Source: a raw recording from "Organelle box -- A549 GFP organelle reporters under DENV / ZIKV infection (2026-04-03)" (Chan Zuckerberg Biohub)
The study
Live A549 human lung adenocarcinoma cells, each well carrying one GFP-tagged organelle marker, were imaged in 3D every 6 hours on a spinning-disk confocal, in two uninfected wells, one dengue-infected well and one Zika-infected well per marker.

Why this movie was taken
It is one field of many in a collection recording organelles alongside cell shape under infection; it was not chosen for what it shows. Virus was added to this well (C5) a few hours before filming; the dose is not given, and no channel reports which cells are infected. Left panel: GFP-tagged GOLGA2, a Golgi marker, as a maximum projection that may not span the cells' whole depth, shown with gamma 0.7 and fixed contrast; the brightest parts can saturate. Right panel: label-free phase of the same field, one plane, reconstructed from brightfield. There are only 4 frames, at 0, 6, 12 and 18 h after the first, so cells can move, divide or detach unseen between them. Scale 0.352 µm per pixel. Bleaching, drift and focus are not corrected. Machine-predicted channels are not shown.

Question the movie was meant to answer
In a dengue-exposed well, do the Golgi marker's distribution and brightness, and the cells' shape and number, change over 18 h, and if so how?

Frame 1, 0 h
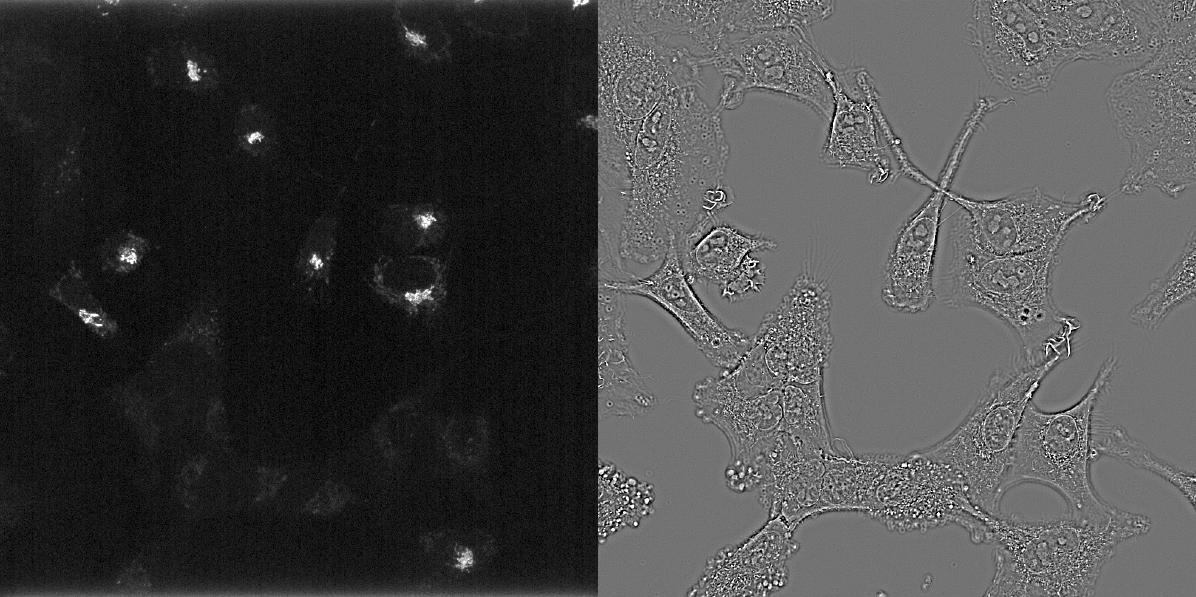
These A549 lung epithelial cells carry GFP-tagged GOLGA2 (GM130), a matrix protein on the cis-Golgi face that helps tether vesicles arriving from the ER and link stacks into a ribbon. In other mammalian cells, dynein gathers that ribbon along microtubules near the centrosome, beside the nucleus. Dengue replicates on ER membranes and buds into the ER; its particles then cross the Golgi, where glycans are trimmed and furin cleaves prM. The experiment asks whether infection disturbs this organelle or the cells' shape and survival.

For now, most brightly labelled cells keep a compact Golgi, a tight, lumpy cluster on one side of the nucleus. One cell of a touching pair also has fainter reticular signal curving around its nucleus, perhaps an extended ribbon or tagged protein outside the Golgi. Cells in the lower cluster show only dim, diffuse perinuclear signal although phase shows them well spread, probably reflecting low tag expression rather than Golgi loss, though dispersal cannot be excluded.

The sparse culture is mostly adherent, with long processes and broad lamellae. Some cells have beaded, bleb-like margins, and a granular one at the field's edge looks stressed. Only hours after virus addition, none of this can be assigned to dengue.

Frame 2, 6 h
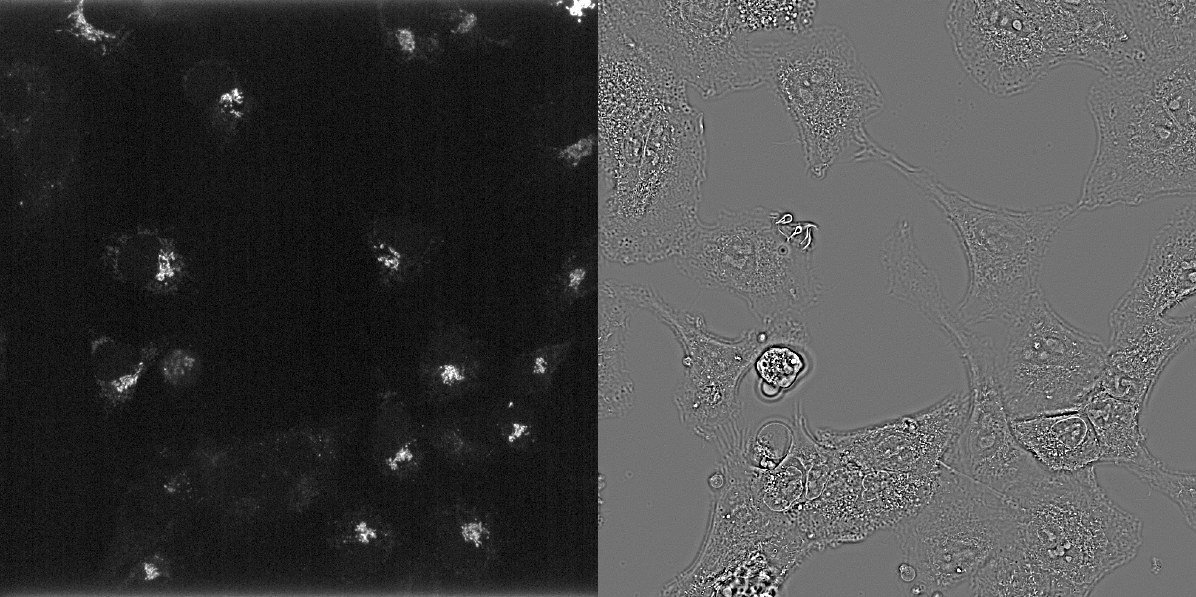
The Golgi stays beside the nucleus but loosens across much of the field while the cells move and flatten. GOLGA2 now fills about 62% of a typical cluster's outline, against 77% at 0 h. The left-centre cell that had a ragged edge is probably the one now lying flat; its compact cluster has opened into loops and lumps, with a fainter arc around the nucleus. Curled strands still lie beside it, so part of that raggedness may have been shed membrane or debris, and the cell itself looks undamaged. Flattening could unfold a ribbon, but cells in uninfected wells flatten over the same interval and keep tight clusters, so flattening alone is a weak explanation. Dengue can expand GM130-labelled Golgi in other cell lines (PMC8648732); infection is therefore possible here but unmarked.

One cell has rounded up with a large blister, its GOLGA2 faint and scattered through the cell body. Mitotic cells in the uninfected wells are smooth-edged, fringed with retraction fibres and hold discrete GOLGA2 dots. This cell lacks those features, so early death is likelier than division, though no chromosomes are visible. In other cells, caspases cleave several golgins during apoptosis (PMC4635215).

More cells show bright Golgi, especially lower right, where cells have crowded together. Migration, unseen divisions or changed expression could explain this. The granular edge cell is gone, detached or moved away. Widespread cell loss is not evident.

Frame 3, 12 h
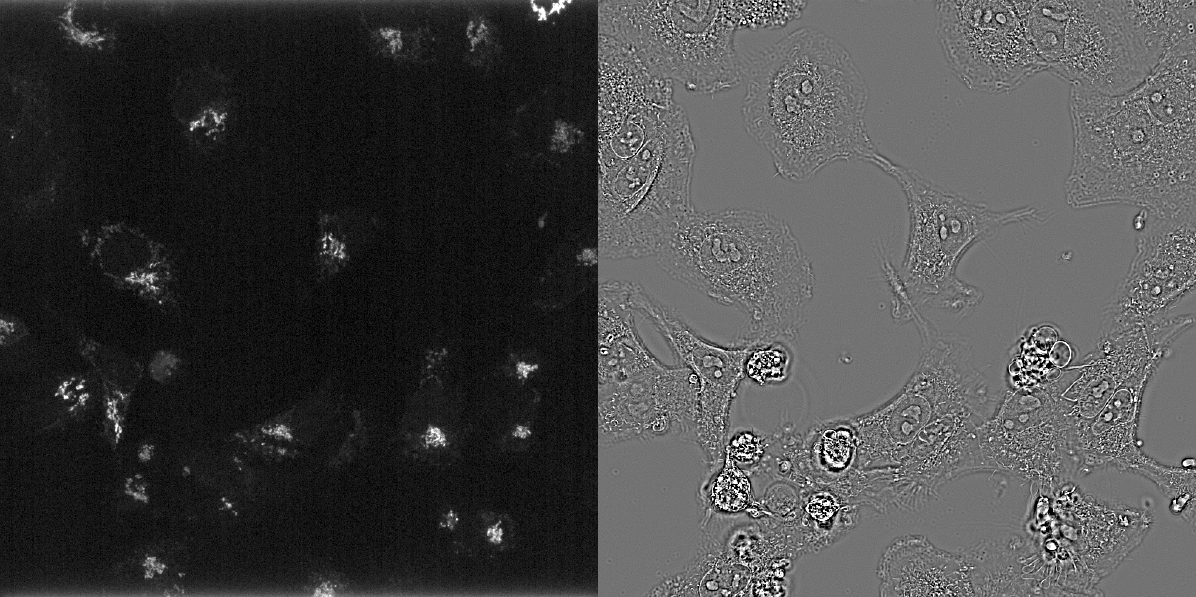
The lower part of the culture is deteriorating while cells elsewhere stay spread. Several cells in the lower-left cluster, and others on the right and lower right, are now round, granular or blebbed, and bare gaps have opened where flat cells lay. Dying or detaching cells look like this, although some, such as a joined pair at lower left, could be dividing. The cell already round at 6 h probably remains so, with its GOLGA2 now smoother and more diffuse; ordinary mitosis should finish sooner, so arrest or death is likelier.

The Golgi is opening in surviving cells too. Several rounding cells hold only small lumps or specks of GOLGA2, consistent with ribbon breakup as cells contract. But the left-centre spread cell also stretches its main cluster into branching strands, while the faint arc around its nucleus persists, and other flat cells have strings and lumps where clusters were solid. GOLGA2 now fills only about half (54%) of a typical cluster's outline. A few cells still keep tight clusters. A brighter, partly scattered Golgi in the lower middle could mean migration or higher expression.

Two other fields of this well show similar loosening and blebbed cells, whereas fields from two uninfected wells keep compact Golgi and go on filling the dish. Dengue is therefore a reasonable candidate, but with one infected well and no infection marker, a well effect cannot be excluded. The surviving cells show a general loosening of the ribbon rather than complete dispersal.

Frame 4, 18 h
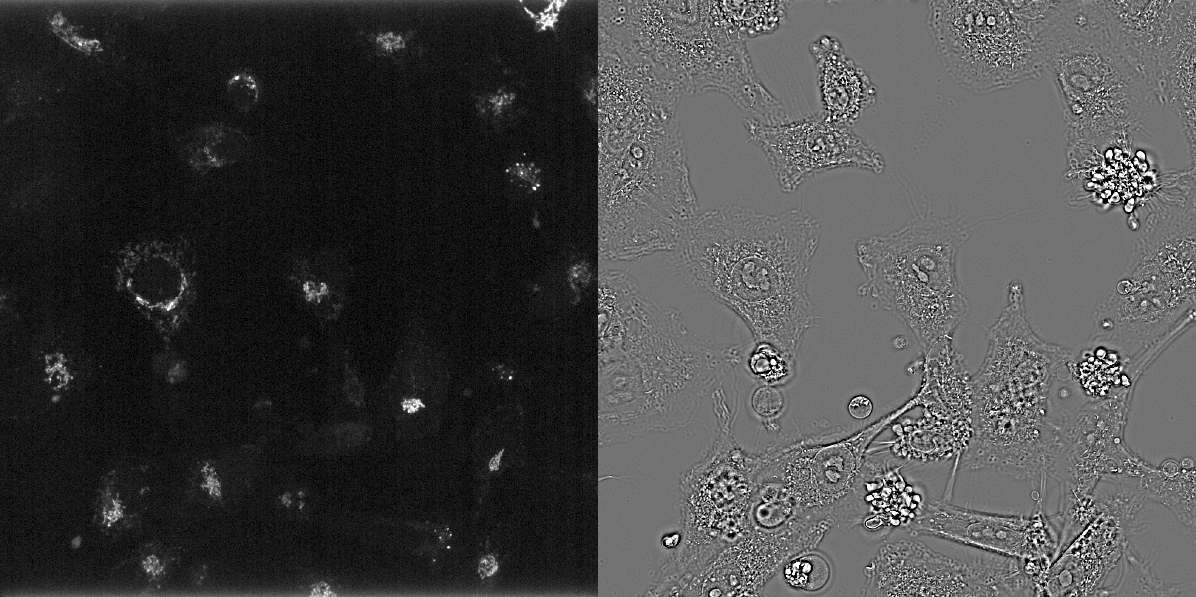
Cell death continues alongside survival, and the Golgi stays loosened in many cells that remain spread. Several cells have contracted into grape-like clusters of blebs, including one newly seen among the upper-right cells, and they hold only GOLGA2 dots or lumps. This fits apoptosis, in which caspases cleave several golgins (PMC4635215), but no death marker confirms it. The round cell below the left-centre spread cell has shrunk, keeps dim, diffuse GOLGA2 and has not re-spread, which favours death over mitosis.

That spread cell now wraps its Golgi around the nucleus, with a fragmented network beyond: the brightest 60° of the perinuclear zone holds about 37% of the signal, against about 76% at 12 h. A granular cell at lower right still keeps a tight, bright cluster. Two smaller touching cells replace the large flat one near the top. They are probably daughters of an unseen division, since each holds about half of its GOLGA2 signal, though the upper one is contracted with a beaded edge. Spread cells again occupy much of the lower-left cluster: some round cells may have recovered, or neighbours moved in.

Over 18 h, GOLGA2's fill of a typical cluster's outline has fallen from 77% to 49%, and cluster peaks have dimmed by about 45%, largely because the signal has spread. Cells or their thin margins cover about 70% of the field, up from 61%. In three uninfected fields clusters stay compact, peaks fall by only 8–25% and coverage reaches 95–99%. Loosening and poor expansion thus mark this dengue-exposed well, but one well without an infection label cannot prove that dengue caused them.

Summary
GOLGA2 (GM130) marks the cis-Golgi, which receives ER cargo; in other cells, dynein holds its ribbon near the centrosome. Dengue particles mature through the same organelle. At 0 h, most brightly labelled A549 cells kept a compact Golgi on one side of the nucleus, while other spread cells were barely labelled. By 6 h, the cells had moved and flattened, and many ribbons had loosened into loops; one cell had rounded and blistered, with dim, scattered GOLGA2, unlike the mitotic cells of uninfected wells. By 12 h, several cells, mainly in the lower half, were round, granular or blebbed and held only small Golgi lumps or specks, while ribbons opened further in flat survivors. By 18 h, the left-centre spread cell's Golgi formed an almost complete ring around its nucleus. Grape-like blebbed cells, probably apoptotic, held dots or lumps, yet many neighbours stayed spread. Two processes thus overlap: a general loosening of the ribbon, absent from uninfected fields, and breakup in contracting, probably dying cells. A few cells kept tight clusters throughout.

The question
Largely answered for what changed, not for why. Golgi distribution changed across the field: GOLGA2 filled 77%, 62%, 54% and 49% of a typical cluster's outline at 0, 6, 12 and 18 h. Two other fields of this well loosened too (78% to 51–59%), while three fields from two uninfected wells stayed at 70–83%. Cluster peaks dimmed by about 45% (8–25% in uninfected fields), while summed signal per cluster fell by about 40% (roughly 25–30% there), so much of the extra dimming is spreading out; focus and bleaching limit this. Shape changed through spreading at 6 h and rounding or blebbing mainly at 12–18 h. Cell number is not directly counted, but cells covered about 61% of the field at first and 70% at 18 h, while uninfected fields went from 56–81% to 95–99%, consistent with death, poorer growth or both. Expansion of GM130-labelled Golgi is known in dengue-infected cells of other lines (PMC8648732), so infection is a plausible cause. It remains unproven here: infected cells are unmarked, the dose is unknown, and all dengue fields come from one well.

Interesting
1. The left-centre spread cell's Golgi opens from a cluster to a perinuclear ring as the cell stays flat: its brightest 60° holds about 84% of the perinuclear signal at 6 h, 76% at 12 h and 37% at 18 h. Loss of centrosomal anchoring or infection could cause this; spreading alone is less likely, since flat uninfected cells mostly keep clusters. The change is fairly certain if this is one cell, the cause unknown. Frequent imaging with centrosome and microtubule labels, then dengue NS3 staining, would separate these.

2. In the lower-left cluster at 18 h, one round body appears enclosed by flat cells. Neighbours may be engulfing a corpse or live cell, which could carry viral material between cells. Confidence is low, since one phase plane cannot exclude overlap; another granular body beside a clear sphere is as likely a dying cell with a blister. 3D membrane labelling, an acid-sensitive dye and viral RNA staining would test it.

3. The probable daughters near the top share the GOLGA2 signal almost equally at 18 h, about half of the earlier cell's each, yet one packs it into a bright, curved Golgi and the other scatters it. Inheritance may thus be even while reassembly differs, or the contracted, beaded daughter may be starting to fail. Kinship is only probable. Minute-scale 3D imaging with a chromosome label would decide.

